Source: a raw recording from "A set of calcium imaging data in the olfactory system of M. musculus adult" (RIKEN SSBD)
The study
In vivo two-photon GCaMP imaging of the adult mouse olfactory system (sensory neurons, their axon terminals, and mitral/tufted cells), comparing activity during nasal airflow and during odors at several dilutions.

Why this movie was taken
It is one recording of many, not chosen for what it shows, and may be uneventful. A living, tracheotomized mouse received guaiacol 1:1000 (name and dilution inferred from the label) for 12 s, with artificial sniffing, one cycle per 0.6 s (inferred). GCaMP3 reports calcium in mitral/tufted cells, inferred to be dendrites in glomeruli. Both panels show the same 493 x 24 µm strip (0.66 µm per pixel). Top: gray fluorescence. Bottom: dF/F against the 48-53 s mean; black no change, red, yellow, white increasing rises, blue, cyan falls. Frames are 0.105 s apart, each the mean of 3 scans, from 48.0 to 75.8 s of an 81 s recording. Odor onset near 55 s is inferred, not recorded; exposure would end near 67 s. Limits: narrow strip, 4 µm blur in dF/F, no offset subtraction, no motion or bleaching correction, no breathing trace.

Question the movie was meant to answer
Does mitral/tufted calcium signal change with sniff cycles or odor exposure and, if so, where, when and in which direction?

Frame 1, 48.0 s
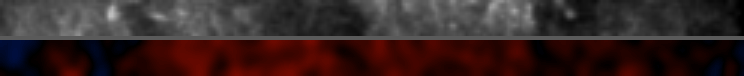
The mitral and tufted cells filmed here are the output neurons of a living mouse's olfactory bulb. Each sends an apical dendrite that normally branches in one glomerulus, where axons from sensory neurons sharing one odorant receptor release glutamate onto it. Periglomerular and short-axon cells shape that input by inhibition. When the dendrites depolarize, calcium enters and GCaMP3 brightens; because the sensor is slow, it smooths spikes and outlasts them. The resting fluorescence is uneven, with textured brighter territories that are probably dendritic tufts of several glomeruli. Narrow dim strips between them may be interglomerular tissue or vessels, whereas the broad dim stretch near the middle could also be glomerular neuropil with fewer labelled dendrites.

Artificial sniffing draws air through the nose about every 0.6 s, and airflow without odor is thought to drive sensory neurons partly through their mechanosensitivity [PMC7378796]. Guaiacol, expected near 55 s, should test which glomeruli add excitation, which are suppressed, and whether sniff locking changes.

For now the tissue is in its pre-odor state. Calcium signal sits slightly above the baseline mean across much of the strip, most clearly over a broad stretch spanning several territories, with small dips at both ends. This weak, shared elevation could be one phase of a sniff-driven rhythm, but slow drift, tissue motion or noise could also produce it, and a single frame cannot separate them.

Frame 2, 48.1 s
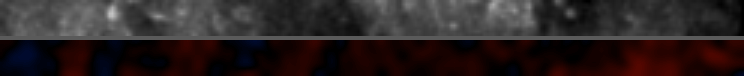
The mitral/tufted dendrites have lost most of their shared calcium elevation in about a tenth of a second, still before the expected odor. The central territories that stood 8-10% above their mean now sit only about 2-3% above it, while the dimmer territory near one end rises faintly and the small dip at the opposite end persists.

The fall is shared by territories more than 200 µm long in all and is several times larger than the frame-to-frame noise of about 1%, so noise alone is an unlikely cause. GCaMP3 smooths and prolongs calcium signals, but a partial decay after the last inhalation, a few percent of resting fluorescence, could still be this quick. Movement in depth, driven by pulse or airflow, is the main rival, since one step of decline cannot tell the two apart. If airflow drives the dendrites, the same territories should continue to a trough and rise again about every 0.6 s.

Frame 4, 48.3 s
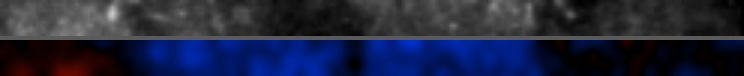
The mitral/tufted dendrites in the central territories are losing calcium signal together, and this now looks more like an organised rhythm than noise. These are the territories that were elevated at 48.0 s, and they have fallen progressively to about 12% below their mean. The decline stops close to the edges of the resting territories: the end territory that dipped earlier is now weakly raised, while the opposite end settles near baseline. Fine bright structures stay in place, which argues against sideways motion, though a shift in depth remains possible.

A small, stepwise fall over about 0.3 s fits the partial decay of a sniff-driven ripple. A value below a mean taken over many cycles may simply be the trough between airflow-driven inputs, so it does not demonstrate inhibition. Different glomeruli probably peak at different sniff phases; recovery of the central territories near 48.6 s would support this. Odor is not yet expected.

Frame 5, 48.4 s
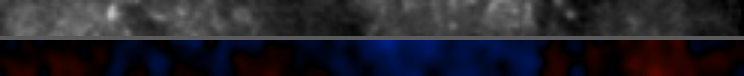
The mitral/tufted dendrites in the central stretch are no longer moving in step. On the side toward the end that rose at 48.3 s, the central territory and the broad dim stretch beside it have climbed back close to their mean, with a small patch slightly above it. The bright territory on the other side stays about 6% below its mean, and the dimmer territory beyond it is now weakly elevated.

If this is sniff-driven, airflow input is probably reaching some glomeruli earlier than others, since receptor sensitivity and local inhibition can shift the phase of their output. A GCaMP3 rise within 0.1 s is plausible. The dim stretch recovers by the same amount and at the same moment as the dendrite-rich part, which is what sparsely labelled dendrites of the same glomerulus would do; spread of out-of-focus signal or a small depth shift could look similar. One partial recovery, slightly ahead of 48.6 s, does not establish a rhythm.

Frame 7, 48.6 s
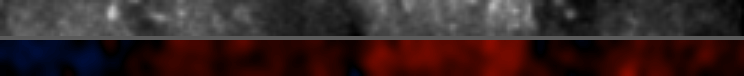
The mitral/tufted dendrites in the central territories regain calcium signal and rise above their mean, the recovery predicted if airflow drives them about every 0.6 s. The territory and dim stretch that began recovering at 48.4 s peak about 0.1 s later, some 10% above their mean, and are already fading. The bright territory beside them goes from its trough to above its mean and is still climbing, visibly brighter even in raw fluorescence. The end territory that rose at 48.3 s is now slightly below its mean, and the opposite end stays weakly elevated.

Sensory input on one inhalation, reaching glomeruli at slightly different times, probably explains this staggered rise; its size, about ten times the frame noise, rules out pure noise. Motion in depth, tied to airflow or pulse, remains a rival, although the dendrites do not visibly shift sideways. The dim stretch again follows its neighbour exactly, as part of the same glomerulus would. One apparent cycle is suggestive, but repeats are needed. Odor is not yet expected.

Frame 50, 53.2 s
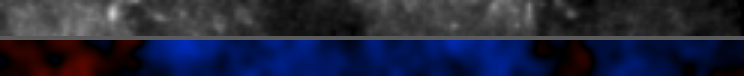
The mitral/tufted dendrites keep a regular rhythm of 0.60 s in every cycle between 48.6 and 53.2 s, before the expected odor, so the earlier ripple was not an isolated swing. Both central territories swing about 11% above and below their mean; in the latest cycle they rise from a trough, pass through a peak and return below their mean by 53.2 s. Averaged over these cycles, the one nearer the end that rose at 48.3 s leads its bright neighbour by about 0.05 s, less than one frame.

This regularity at the expected sniff rate makes airflow-driven input convincing: airflow probably excites sensory axons at each inhalation, with small glomerulus-specific delays. The present low signal is therefore a trough, not evidence of odor inhibition. The end territory ripples weakly and nearly opposite, which could be a different sniff phase or phasic inhibition, but airflow-locked depth motion could also produce it.

The opposite end has slipped from slightly above to slightly below its mean. On the way it shows one brief rise to about 6% near 51.6-51.8 s, shared across the territory, so its level probably follows changes in ongoing activity as well as any slow drift or bleaching.

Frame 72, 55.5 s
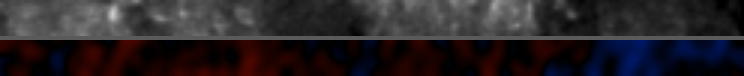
The mitral/tufted dendrites run through more regular sniff-like cycles after 53.2 s, but the last one ends differently, and this is probably the first sign of the odor. Both central territories fall to a trough about 12% below their mean near 55.0 s. The one nearer the anti-phase end rises first, and its bright neighbour peaks by 55.3 s, keeping the earlier order. The rise takes only 0.1 to 0.2 s, as expected for synchronous sensory input, and the peak is no larger than before.

The earlier central territory then dips only about 4% below its mean at 55.4 s and is slightly above it by 55.5 s, while its neighbour stays near 2% above. Nearly every earlier trough reached 8-13% below the mean, so this is a break in a very regular pattern. Guaiacol, expected about now, could be adding excitation that fills the trough. An irregular sniff or depth motion could do the same, so one shallow trough is not proof of an odor response. The far end remains low, as before the expected onset, so this is not evidence of odor suppression.

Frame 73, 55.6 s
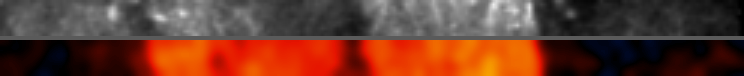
The mitral/tufted dendrites in both central territories now take up calcium abruptly, almost certainly because guaiacol has reached the nose and its sensory axons are releasing glutamate onto them. Within about 0.1 s, dF/F goes from near baseline to 30-50%, far above the 10% ripple, and the same fine dendritic structures brighten in place in raw fluorescence. Sharp edges beside nearly unchanged neighbours make motion or an irregular sniff very unlikely.

The two active zones are each roughly 120-130 µm wide. That is large for a mouse glomerulus, whose effective diameter has a median of about 78 µm [PMC12686850], so either zone may hold more than one glomerulus; both are evidently sensitive to guaiacol. They rise within the same frame, so no order can be resolved. The surge starts where the airflow rhythm should have been leaving its trough, so it probably rides on the next inhalation rather than lagging it.

The broad dim stretch rises with its neighbour, so it is probably sparsely labelled glomerular neuropil; only a narrow, weakly responding strip separates the zones. Both ends stay near baseline, showing no clear suppression.

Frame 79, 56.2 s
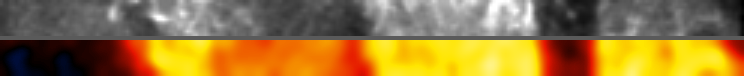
Guaiacol now recruits a third group of mitral/tufted dendrites, in the far-end territory that had been low. It starts about 0.1 s after the central zones and climbs steeply until about 55.9 s, as dendritic branches brighten in place. Its axons may be less sensitive to guaiacol, or local inhibition may delay its output; its resting fluorescence is low, so its percentage rise cannot be compared directly with that of brighter glomeruli.

The bright central glomerulus peaks at 55.8-55.9 s, drops by 56.1 s and rises again at 56.2 s, about 0.6 s after its first surge. A second odor-laden inhalation probably drives this, with calcium only partly clearing between sniffs. The far-end territory shows a shallower dip about one frame later, as a delayed version of the same rhythm would.

The other central zone climbs more slowly and peaks near 56.1 s, about 0.2 s after its bright neighbour. It also divides: the 40-50 µm nearest the anti-phase end reach roughly 80-90%, while the rest, textured and dim alike, reach about 60%. The step falls inside the textured part, so uneven labelling does not explain it simply; two glomeruli, or parts of one with different dendrites, are possible. The anti-phase end shows only weak, patchy dips, insufficient to claim inhibition.

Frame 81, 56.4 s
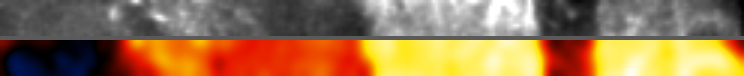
The mitral/tufted dendrites now divide by timing: guaiacol drives the bright central and far-end groups upward, while the other central zone loses calcium. The first two climb past their 56.2 s levels, to about 100% or more, so a second odor-laden inhalation is summing on calcium left from the first. The rise is the upstroke of another sniff cycle, and it is too early to call it a sustained step.

In the declining zone, the strongly responding part and the rest fall together over 0.2 s while keeping their difference in amplitude, which favours shared input, though it does not prove one glomerulus. Before odor this zone led its bright neighbour by about 0.05 s; now it peaked about 0.2 s after it, so guaiacol has reversed their order. A slower sensory response to guaiacol than to airflow, or local inhibition that reshapes the cycle, could do this. Fading axonal drive could also be cutting its output.

At the anti-phase end, the shallow dips deepen and spread. Lateral inhibition is possible, but this end already dipped rhythmically before odor, so only a dip outlasting several sniffs would support suppression.

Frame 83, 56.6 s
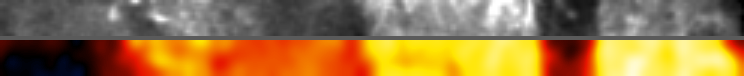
The guaiacol-driven mitral/tufted dendrites still follow the sniff cycle on top of a raised calcium level, with the glomeruli out of step. The bright central group peaks at 56.4-56.5 s, then loses about a fifth of its signal at 56.6 s, roughly 0.5 s after its last trough. Input probably pauses between inhalations, and calcium clears only partly. The far-end group has only begun to fall, which fits its delay of about one frame; longer-lasting drive could add to this.

The other central zone does the opposite: its decline levels off and its dendrites regain signal by 56.6 s, in both its stronger and weaker parts. It again peaks about 0.2 s after the bright group, which is too large a shift, and in the wrong direction, to be the small lead it had before odor. Its odor-driven output therefore follows a later part of each sniff. Each of its peaks is lower than the last, so it is already declining while the other two groups hold their level.

At the anti-phase end, the dips shrink from 56.5 s and are mostly back at baseline by 56.6 s. They did not outlast a sniff, which weakens the case for sustained lateral inhibition; phasic inhibition or airflow-locked depth motion remains possible.

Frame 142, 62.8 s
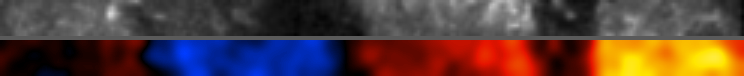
Guaiacol has split the mitral/tufted output: between 56.6 and 62.8 s one glomerular group stays excited, one adapts, and one goes from excitation to suppression, all while odor should still be present. The central zone next to the anti-phase end falls in sniff-sized steps, reaches its pre-odor mean near 58.2 s, less than 3 s after onset, and settles about 14% below it by 62 s. That is deeper than its pre-odor troughs, and its ripple has almost vanished, so even its airflow-driven activity seems lost. Its parts fall together, structures hold position and neighbours stay bright, making motion or bleaching unlikely.

Inhibition through periglomerular or short-axon cells, recruited by active glomeruli, may outweigh fading sensory input; adaptation of the sensory neurons that also removes their airflow response could do the same.

The bright group adapts steadily, its peaks falling from about 100% to 27%, yet it still swings with every sniff and nearly reaches baseline by 62.7 s. Its edge toward the far-end group stays higher. The far-end group declines only partly, from about 118% to a plateau near 70-75%, with a clear ripple of its own that peaks about 0.1 s after the bright group. The anti-phase end stays near its mean and only ripples.

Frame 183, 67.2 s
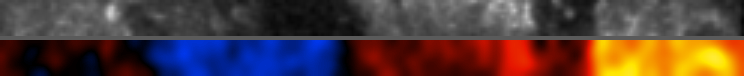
The three mitral/tufted response states persist more than 4 s later: one glomerular group stays strongly excited, one follows sniffs, and one remains suppressed. The suppressed zone is about as far below its pre-odor mean as at 62.8 s. Its remaining ripple is only 1-2% and runs opposite to the bright group, in step with the anti-phase end, so its own airflow-driven activity has probably been lost. Sustained inhibition or loss of sensory drive both fit.

The bright group keeps adapting: its peaks shrink from about 25% to 14-18%. It is high at 66.5-66.6 s, falls to its mean near 67.0 s, then climbs again with what is probably the next inhalation. Its edge beside the far-end group clears less completely, perhaps because those tufts receive longer drive.

The far-end group again peaks about 0.1 s later, near 66.7 s. It has slipped only from about 72% to 65%, so most of its adaptation came earlier, and it still swings by nearly 20% with each sniff. The anti-phase end swings opposite the bright group, and its mean has crept up to about 5%. Odor should end about now, but no offset response is evident.

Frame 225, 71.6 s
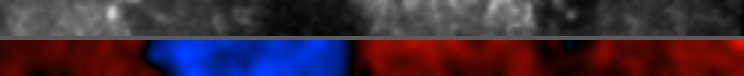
The end of guaiacol sets off an offset response: as the far-end mitral/tufted dendrites fall silent, the bright central group is driven harder again. The far-end group drops from about 69% to 31% between 67.4 and 67.9 s, about 12 s after onset, then declines slowly. In the same half second the bright group's sniff peaks start to grow, from 14% at 67.3 s to about 50% at 68.4-69.0 s, and are still about 45% at 70.2 s before falling to 32% by 71.4 s. It empties to a low level between sniffs, so input arrives in bursts.

Release from inhibition recruited by the far-end group could cause this, since the two changes coincide. Guaiacol leaving the nose is an alternative, because a falling dose may excite this glomerulus better than the full dose; incomplete odor clearance is a known cause of brief post-odor transients [PMC6597857].

The anti-phase end also rises, to about 12-14% on average and 19% at peaks, keeping its opposite rhythm. The far-end group's remaining ripple switches to that rhythm, so part of this signal may be shared through out-of-focus light or depth motion. The suppressed zone sinks from about -13% to -17% and loses nearly all ripple. Suppression therefore does not need continued far-end excitation. Slow sensory adaptation fits; presynaptic GABA-B inhibition is less likely, since most mitral/tufted suppression survives GABA-B block [PMC8578712].

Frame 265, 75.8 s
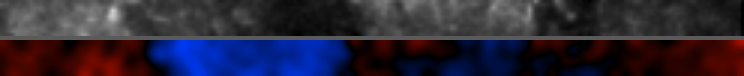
The mitral/tufted dendrites of the excited glomeruli are nearly back to airflow-driven activity, while the central zone remains suppressed about 8 s after odor apparently ended. The bright group's offset response fades, its peaks shrinking from 28% near 72 s to about 15%, and from about 73 s its troughs again reach or pass below the pre-odor mean. In the last cycle it falls below that mean at 75.4 s, peaks at 75.6 s and is near it again by 75.8 s. Its calcium now clears between inhalations, so little residual guaiacol drive remains. The far-end group and the anti-phase end both drift down toward baseline, their faint ripples still opposite the bright group and in step with each other, so a shared source such as depth motion remains possible.

The suppressed zone is beginning to regain its rhythm. From about 74.2 s its ripple returns, and in three successive cycles the peaks climb to -13%, -11% and -8% while the troughs stay near -17%. These peaks lead the bright group's by about 0.1 s, the pre-odor order. Airflow input is therefore probably returning before the resting level does, as expected if sensory neurons recover from adaptation or a slow brake lifts. Full recovery is not seen.

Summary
Mitral and tufted cells collect sensory-axon input in glomeruli, where local inhibition shapes their output; GCaMP3 reports the resulting dendritic calcium. Before odor, two central zones ripple by about 11% every 0.60 s, probably driven by airflow, one leading the other by about 0.05 s. At 55.6 s both surge together, almost certainly as guaiacol arrives, and a far-end group follows about 0.1 s later.

The responses then separate. The bright central group follows sniffs on a raised level that adapts from about 100% to under 20%. The other central zone peaks about 0.2 s later in each sniff, returns to its pre-odor mean near 58.2 s and is then suppressed, to about -14% during odor and -17% afterwards. The far-end group peaks near 118% at 57 s and holds a rippling plateau near 65-75% until 67.6 s, 12.0 s after onset, matching the inferred exposure.

Odor offset is a second event. As the far-end group drops, the bright group rebounds to about 50% at each sniff between 68.4 and 70.2 s, and the anti-phase end rises to 12-14%. By 75.8 s the excited groups are near baseline; the suppressed zone is still low, but its sniff ripple has been returning since about 74.2 s.

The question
The movie answers both parts. Odor raises calcium in both central zones at 55.6 s and in the far-end group 0.1 s later; one central zone then reverses to suppression. Offset brings a fall in the far-end group and rises in the bright group and the anti-phase end. The same onset order, reversal and 12 s duration appear in three other guaiacol trials from this field; the bright group's sniff peaks grow clearly at offset in two of those three.

A 0.60 s rhythm is present in every pre-odor cycle and continues through odor in the bright and far-end groups. Without a breathing trace, locking to airflow remains an inference, though its rate matches the sniffing. Sideways motion with each cycle is at most about 0.1 µm; depth motion cannot be excluded, especially for the weak opposite ripple of the anti-phase end. Guaiacol specificity is untested here.

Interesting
1. One central zone is excited, then suppressed below its pre-odor troughs, for at least 8 s after odor apparently ends. Sensory adaptation is a good candidate, because prolonged odor can reduce glomerular responses through the sensory neurons themselves [PMC4585128]. Presynaptic GABA-B inhibition is less likely, since mitral/tufted suppression largely survives its block [PMC8578712]; postsynaptic inhibition remains open. The reversal is certain, its cause is not. Imaging sensory terminals and mitral/tufted dendrites together would separate these.

2. The bright group rebounds at odor offset, just as the far-end group falls. Release from lateral inhibition, or a better response to a falling guaiacol dose, could explain it. The event is clear; the cause is a guess. Silencing the far-end glomerulus, or stepping the dose down instead of off, would test it.

3. The suppressed zone leads its bright neighbour by 0.05 s on airflow, but peaks about 0.2 s after it once odor excites both, and leads again as its ripple returns. The same glomerulus may therefore take different sniff phases for airflow and odor. Confidence in the reversal is good, because it spans several sniffs, but the lead is below one frame and rests on averaging. Faster imaging with an airflow trace and changed sniff rates would test it.

